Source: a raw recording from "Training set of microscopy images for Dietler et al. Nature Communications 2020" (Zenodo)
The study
The authors gathered phase-contrast images of live budding yeast (Saccharomyces cerevisiae, W303 background) to train YeaZ, a neural network for segmenting yeast cells. The whole collection includes normally growing, cell-cycle-arrested mutant and DNA-damaged cells, in glucose, galactose or raffinose.

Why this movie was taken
It is one of many training recordings, not a designed experiment with a control. Its genotype, sugar, treatment and any stimulus times are not recorded. Per the general methods, cells grew in a CellASIC microfluidic chip in synthetic complete medium and were imaged with a 60x objective. There is one greyscale phase-contrast channel and no fluorescent marker; bright rims around cells are optical halos. The field is a crop of a larger image, 461 x 545 pixels at about 0.108 µm per pixel (inferred), so roughly 50 x 59 µm. There are 42 frames in stored order, taken to be time order; the frame interval, its evenness and the real start and end times are unknown. Contrast is fixed throughout, and frames were not registered, so shifts of the whole field may be stage drift.
Question the movie can be used to answer: what do the number, size, shape, budding and arrangement of the cells do over the recording, if anything, and do individual cells differ?

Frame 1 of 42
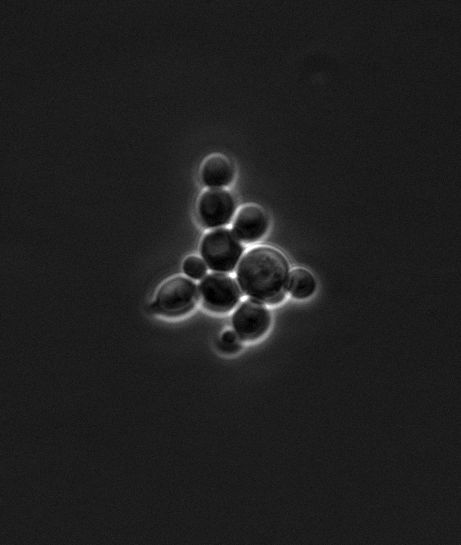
This is a small clone-like cluster of budding yeast, about eleven or twelve bodies counting buds, held in a thin flow chamber that keeps them nearly in one layer. Each cell normally grows by polarising secretion through Cdc42 and actin to one site. There a bud swells, receives a nucleus, and is cut off by a septum, and mother and daughter often stay touching afterwards. The recording can test whether these cells keep cycling, arrest while still enlarging, or stop, and whether they all do the same; genotype and treatment are unknown.

The cluster appears to hold cells at different cycle stages. Most bodies are round and about 4 µm across, while small ones of 2–3 µm sit against larger neighbours and are probably buds, though a still frame cannot show which pairs remain joined. One cell stands out at about 5.5 µm, with a paler, granular interior. It could be an older mother, a vacuole-rich cell or a failing one. The leftmost cell tapers to a dark tip, perhaps a young bud or a mating-like projection. The dense, phase-dark interiors of the others suggest intact cytoplasm. Open space surrounds the cluster, so crowding should not limit early growth.

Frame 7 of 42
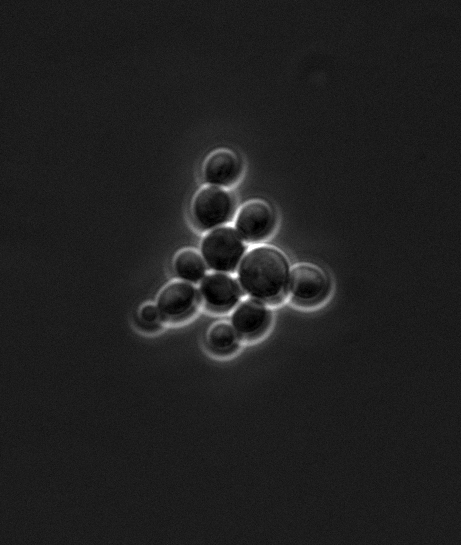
The cluster is growing mainly through its buds, as expected of cells in the budded part of the cycle, when Cdc28–cyclin activity directs actin cables and secretion into the daughter. The leftmost cell's dark tip has rounded into a small bud behind a narrow neck, so it was an emerging bud, not a mating projection. The bud-like body beside the largest cell has widened from about 3 to 4 µm, the small one on the left from about 2.5 to 3.4 µm, and the bottom bud has also swollen. The presumed mothers change much less, as polarised growth predicts.

The largest cell stays about 5.5 µm wide with an intact outline. If the enlarging neighbour is its bud, it is still feeding a daughter and is probably not failing, though phase contrast cannot prove that connection. The buds remain at different sizes, so the cells are out of phase. Aside from the leftmost bud becoming distinct, no new body has clearly appeared, and completed divisions cannot be identified yet.

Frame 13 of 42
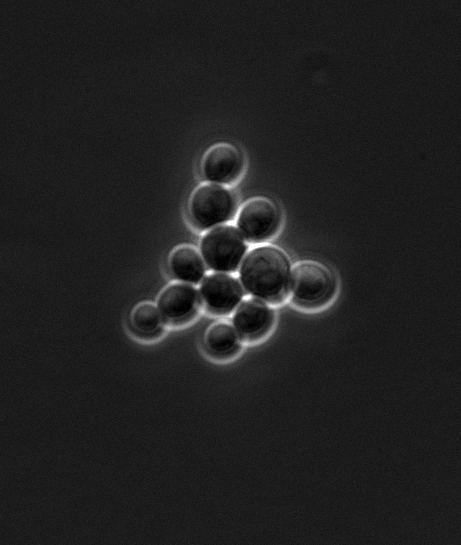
The cluster keeps adding mass without visibly starting new cycles: twelve bodies remain twelve, and the smaller partners take only about half of the growth. The leftmost bud is the fastest, its interior widening steadily from about 2 to nearly 3 µm while its presumed mother barely changes, so secretion is probably still directed through that neck. The small left-hand cell and the bottom bud each gain roughly 0.4 µm. The upper cell beneath the topmost one and its right-hand neighbour, which carry no visible bud, also widen by about 0.3–0.4 µm, so some whole cell bodies are enlarging too, and the outer bodies spread apart slightly.

The largest cell's neighbour has reached about 4–5 µm, approaching its presumed mother's size, yet neither has a visible new bud. They could be a large-budded cell delayed before mitosis, or two divided cells in G1 that still touch; phase contrast shows neither nuclei nor septum. The large cell's granules and ring-like outlines change position between frames, consistent with mobile organelles, perhaps vacuoles or lipid droplets, in a living cell. With no known frame interval, the lack of new buds is not yet evidence of arrest.

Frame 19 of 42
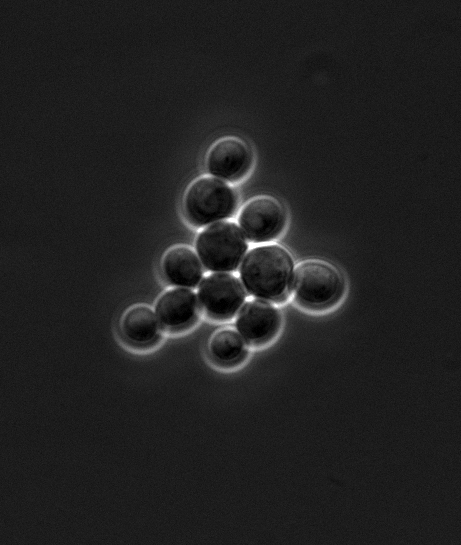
The cells are still enlarging without producing a visible new bud, and growth has now spread to most of the cluster. The upper cell beneath the topmost one has widened by about half a micrometre, from roughly 4.2 to 4.8 µm, and the two central cells and the bottom-right cell have each gained about 0.5–0.7 µm. Such enlargement of whole cell bodies suggests more isotropic wall growth, either in unbudded G1 cells nearing Start or in cells whose cycle is blocked while synthesis continues. The leftmost bud also grows, to about 4 µm, whereas the bottom bud and the largest cell gain only about 0.2 µm, so the cells differ.

The topmost cell has pivoted on its neighbour by about 10 degrees, which fits either a completed division or a flexible neck. Rounded paler compartments, probably vacuoles, have become clearer in the upper cell and its right-hand neighbour. The count remains twelve although the cluster holds nearly twice its starting volume (estimated from outlines). Biosynthesis has therefore not stalled, and budding lags behind growth whatever the frame interval; a delay before Start is more plausible, though some cells may simply be midway through a cycle that began with a small bud.

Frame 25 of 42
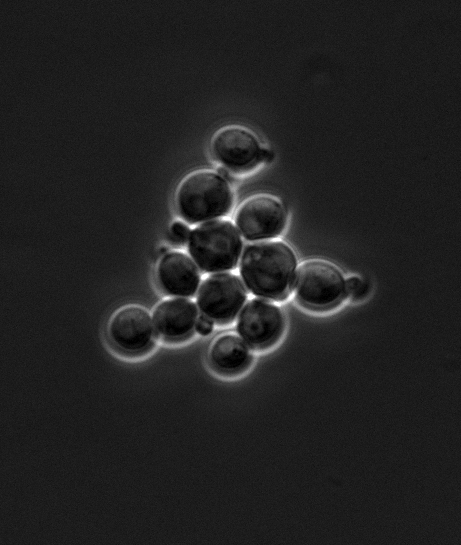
At least six cells have passed Start and are budding almost together, so this was not a lasting arrest before budding. In such cells, G1 cyclin–Cdc28 activity normally lets Cdc42 form one polarised patch, where actin cables focus secretion and the wall bulges outward. Two sites lead at about the same time: the largest cell's right-hand neighbour tapers and then forms a bud about 2 µm wide behind a narrow neck, and a dark bud emerges in the gap between the lower-left and lower central cells, its parent unclear. Buds follow on the topmost and upper central cells. Tiny ones have just appeared beside the small left-hand cell and between the two uppermost cells.

The right-hand neighbour's own bud makes it very probably an independent cell in a new cycle, weakening the earlier pre-mitotic delay idea. The upper and upper central cells more than doubled in volume before any bud showed, and cells budding now range from about 4.2 to 5.4 µm, so reaching one common size does not explain the timing. Together with the clustering, this suggests release from a shared G1 delay, perhaps a nutrient or cyclin change, though chance synchrony among relatives remains possible. In other work, yeast held before bud emergence kept growing isotropically and budded once released [PMC6303054]. The largest cell, the leftmost cell and the bottom pair show no clear new bud.

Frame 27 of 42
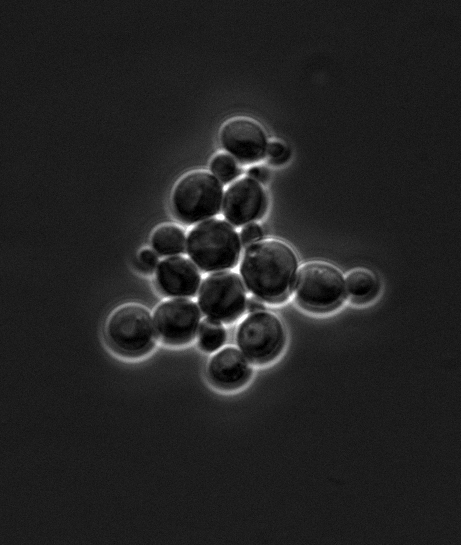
The cluster is now well into a wave of budding, and the daughters take most of the visible growth, as expected when actin cables direct secretion through each neck. About nine buds accompany the original twelve bodies. The bud left of the upper central cell widens from roughly 2 to 3–4 µm in two frames, and the right-hand and lower-gap buds each gain about 1 µm. The leftmost bud earlier needed about six frames for a similar gain, yet the cluster's total volume still rises at about the same rate as just before the wave, roughly 4% per frame. The fast filling therefore probably reflects growth switched from whole cell bodies into the buds of larger mothers, more than a faster metabolism or a longer frame interval.

Three more buds appear: on the outer side of the upper-right cell, beside the largest cell's upper edge, and faintly between the largest and bottom-right cells. The second probably belongs to the largest cell, suggesting that it too has re-entered the cycle. Expanding buds probably push the topmost cell and bottom pair outward and wedge the upper-right cell inward. The leftmost and bottom cells, both buds earlier, remain unbudded, consistent with the longer G1 typical of small daughters [PMC2756959].

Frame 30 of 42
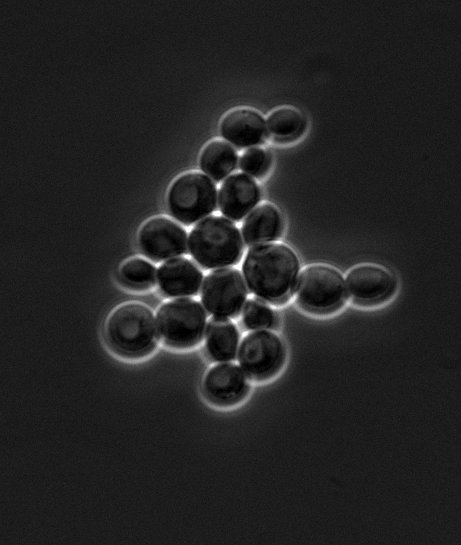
The cluster has moved from starting buds to filling them. No new body appears, so the count stays at about 21, and most visible growth goes into the nine buds while their mothers change little. The topmost bud widens steadily from about 2.3 to 4 µm, and the faint body between the largest and bottom-right cells becomes a clear bud of about 3.4 µm. This is expected of S/G2 cells, in which mothers supply membrane and wall material through the neck. Several buds are oval, notably the right-hand one, suggesting that tip-directed growth persisted before any switch to even expansion.

A persistent dark bridge now points to the lower central cell as probable parent of the lower-gap bud. The bottom pair moves outward by up to about 2 µm, probably pushed by the buds growing above it.

The leftmost and bottom cells remain unbudded but each widen by about 0.3 µm, and the lower-left cell by about 0.4 µm, more than most budded mothers do. Bodies without a new bud thus still enlarge as a whole, and since the leftmost is now as large as cells that budded earlier, small size alone may not explain its delay. No division can be identified.

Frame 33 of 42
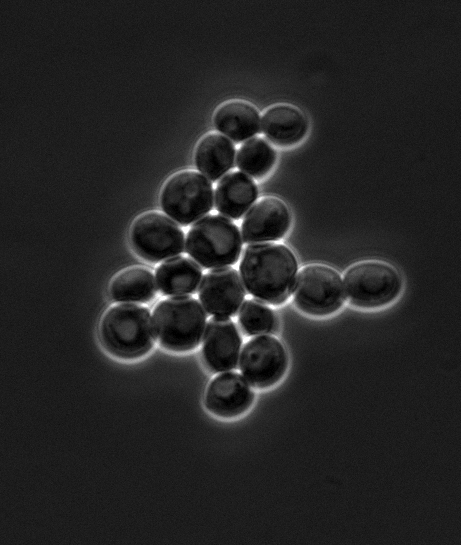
The budding wave is in its late filling phase: most buds approach mother size, but no new body is clear and the count stays at about 21. The right-hand bud lengthens from about 5 to 6 µm, now exceeding its mother, and the topmost bud nearly matches its own. Cells this large-budded are normally nearing or passing through mitosis, though nuclei and septa are invisible here. The bud between the largest and bottom-right cells lags, gaining only about 0.3 µm.

The small left-hand cell's bud swings onto the leftmost cell, probably pushed by the growing bud above, around a flexible neck. The leftmost and lower-left cells remain unbudded but widen slightly, suggesting growth before Start. The bottom cell's outer edge becomes angular only now, perhaps a bud beginning.

In the upper central cell, a small ring gives way to a broad pale compartment, probably vacuoles fusing or swelling. A dark particle shifts within the bottom-right cell's pale compartment, like a mobile vacuolar granule.

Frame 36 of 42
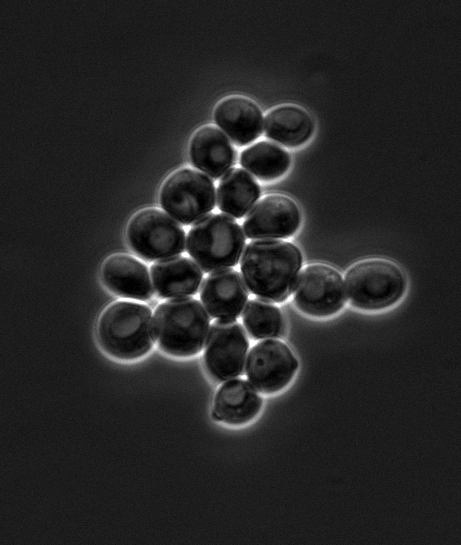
The bottom pair has now joined the cycle late. The bottom cell's angular outer edge becomes a tiny dark bud, confirming the earlier suspicion. The bottom-right cell, still round at first, then draws its free side into a point with a dark tip, very probably another bud emerging. Both sites probably mark new Cdc42-directed secretion after Start. Counting both gives about 23 bodies.

A normally cycling cell does not start a second bud before dividing from its first. The bottom-right cell has therefore either already divided from the small body above it, or that slow-growing body belongs to another parent. The largest cell already seems to carry the bud on its upper edge, so by exclusion the bottom-right cell is a plausible parent and this may be its second bud, but no neck settles it.

Elsewhere the older buds are still filling. The bud on the upper-right cell lengthens from about 4.3 to 5.2 µm as it turns outward from its presumed mother, and the small left-hand cell's bud enlarges and swings away from the leftmost cell. This could mean separation or just flexible necks; no division is proven. The leftmost and lower-left cells remain without visible buds, so the cells are still out of step.

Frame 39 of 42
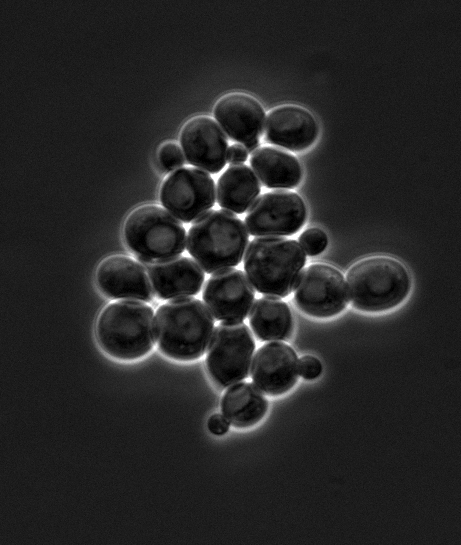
The cluster is beginning another round of budding, so at least some cells that filled a daughter have probably completed division. Two buds emerge at about the same time. One starts as a faint bump at the outer corner of the largest cell, then rounds to about 3 µm. If the body above this cell was its previous bud, as suspected, they have divided: rebudding normally requires mitotic exit, a fall in Clb–Cdc28 activity and a new Start.

The other grows to a similar size on the outer flank, where the cell just below the topmost one meets the upper cell; either could be its parent. A third appears slightly later in the gap between the upper cells, with its parent unclear; those neighbours move apart, probably wedged by it. The topmost cell also shows a dark inner tip, perhaps another bud. The count reaches about 26.

The bottom and bottom-right buds swell to roughly 2.3–2.6 µm behind clear necks, confirming the latter as a bud. The right-hand pair and lower-left cells show no new buds, so division timing still varies.

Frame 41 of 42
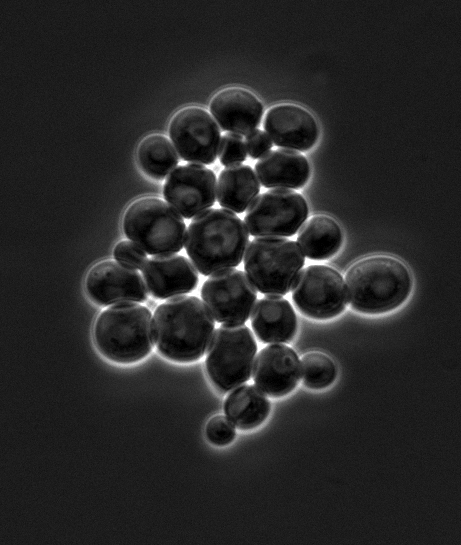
The cluster's second budding round is now clearly under way, with mass going mainly into young daughters, as expected of S/G2 cells whose secretion is focused through the neck. The largest cell's new bud swells from about 3 to 4.5–5 µm in two frames, as does the one on the upper outer flank, while the bottom-right and bottom buds gain roughly 1 µm or more. The topmost cell's dark tip becomes a distinct bud, confirming the earlier suspicion. Another bud, parent unclear, emerges between the vacuolated upper-left cell and the cells below it, bringing the count to about 28.

Buds inside the cluster are squeezed into angular shapes, whereas those at its edge stay round. The growing daughters, still expanding under turgor, probably wedge neighbours outward by about 1 µm.

Pale compartments in the central cells change shape from frame to frame, consistent with dynamic vacuoles. The right-hand and lower-left pairs remain without new buds, so the cells are still out of step, and a cluster-wide arrest is ruled out.

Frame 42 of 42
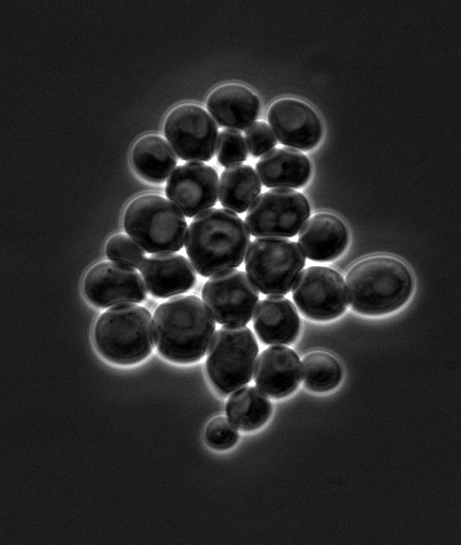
The cluster ends the recording filling its latest buds: no new body appears, and the count stays at about 28, up from twelve at the start. The bottom and bottom-right buds, the largest cell's bud and the bud on the left flank each gain roughly 0.3–0.5 µm, while most larger bodies hardly change, as secretion directed into daughters predicts. The two buds wedged among the uppermost cells also enlarge, and their neighbours shift outward, probably pushed by turgor-driven wall expansion.

Vacuoles appear to be remodelling: the upper-right central cell's irregular pale compartment resolves into separate rounded ones, and the ringed compartment in the upper-left central cell becomes one smooth disc. Fission and fusion could explain this, though a small focus change could contribute.

The right-hand and lower-left pairs still lack new buds, and phase contrast cannot tell large-budded cells before division from touching G1 cells. Overall, the cluster first doubled its volume without starting a visible bud, then budded in a wave, and then began a second, less synchronous round.

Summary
Budding yeast grow by directing wall and membrane material to one Cdc42-marked site. The bud fills through a narrow neck and, after mitosis, is cut off by a septum. Times are frame numbers because the interval is unknown.

Twelve bodies were present at frame 1. Through frame 19 none was visibly added, yet growth never stopped: existing buds and several whole cells enlarged, and estimated total volume about doubled by frame 22. That suggests growth before Start or during a cell-cycle delay. From frame 22 cells began budding almost together, at least six by frame 25, and by frames 27–30 there were about 21 bodies. The new buds then filled while most mothers changed less. The bottom cell budded late, by frame 36; the bottom-right cell budded with it, perhaps for a second time. From about frame 37 a second, looser round began, so some earlier cycles had probably ended in division. The count reached about 28 at frames 41–42. Swelling daughters seemed to push neighbours apart, and interior cells became angular while edge cells stayed round. Pale compartments, probably vacuoles, became more conspicuous.

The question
The movie answers this partly. Number clearly rises, from twelve bodies (frames 1–19) to about 21 (frame 30) and 28 (frame 42), counting buds. Many cells also enlarge, and the compact cluster spreads, with interior cells pressed into polygons. Budding comes in a clustered wave (frames 22–27), then a less synchronous round (frames 36–42). Individuals differ: the bottom cell buds late, and the lower-left pair adds no visible bud after the one present at frame 1. Permanent cluster-wide arrest is ruled out. Growth rates per hour, division times and the cause of the budding delay remain unknown, because the interval and treatment are unrecorded and nuclei and septa are unseen.

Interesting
1. The lower-left pair enlarges without rebudding while neighbours bud. Up to frame 22 the bud grew and its mother hardly changed; afterwards both swelled together from about 4 to 6.5 µm, roughly fourfold in volume, with a narrow dark bridge still between them. It could be one large-budded cell blocked before mitotic exit, perhaps by a checkpoint, or two divided cells delayed in G1. The missing buds are clear (high confidence); the cause is open (low). Test with a histone marker, a septin or Myo1 marker, and Rad52 foci.

2. Budding clusters after a doubling of volume in which no bud started, and unbudded cells of different sizes then bud together. Release from a shared block before Start, or a nutrient shift, could do this; the grouping could also be chance among relatives. Later buds fill two to four times faster per frame, but total volume growth quickens only modestly (doubling in about 20 frames before frame 22, about 14–15 after), so a longer frame interval alone does not explain it; larger mothers feeding their buds probably contribute. Confidence in the cause is low. Test with recorded timestamps, controlled medium shifts and Whi5 localisation.

3. The right-hand bud reaches about 7 µm long, outgrowing its roughly 6 µm mother, and neither visibly rebuds by frame 42. Prolonged bud growth during mitotic delay is possible, as is completed division followed by daughter growth. The size difference is fairly certain, the delay uncertain. Test with nuclear and neck markers, following the pair longer.

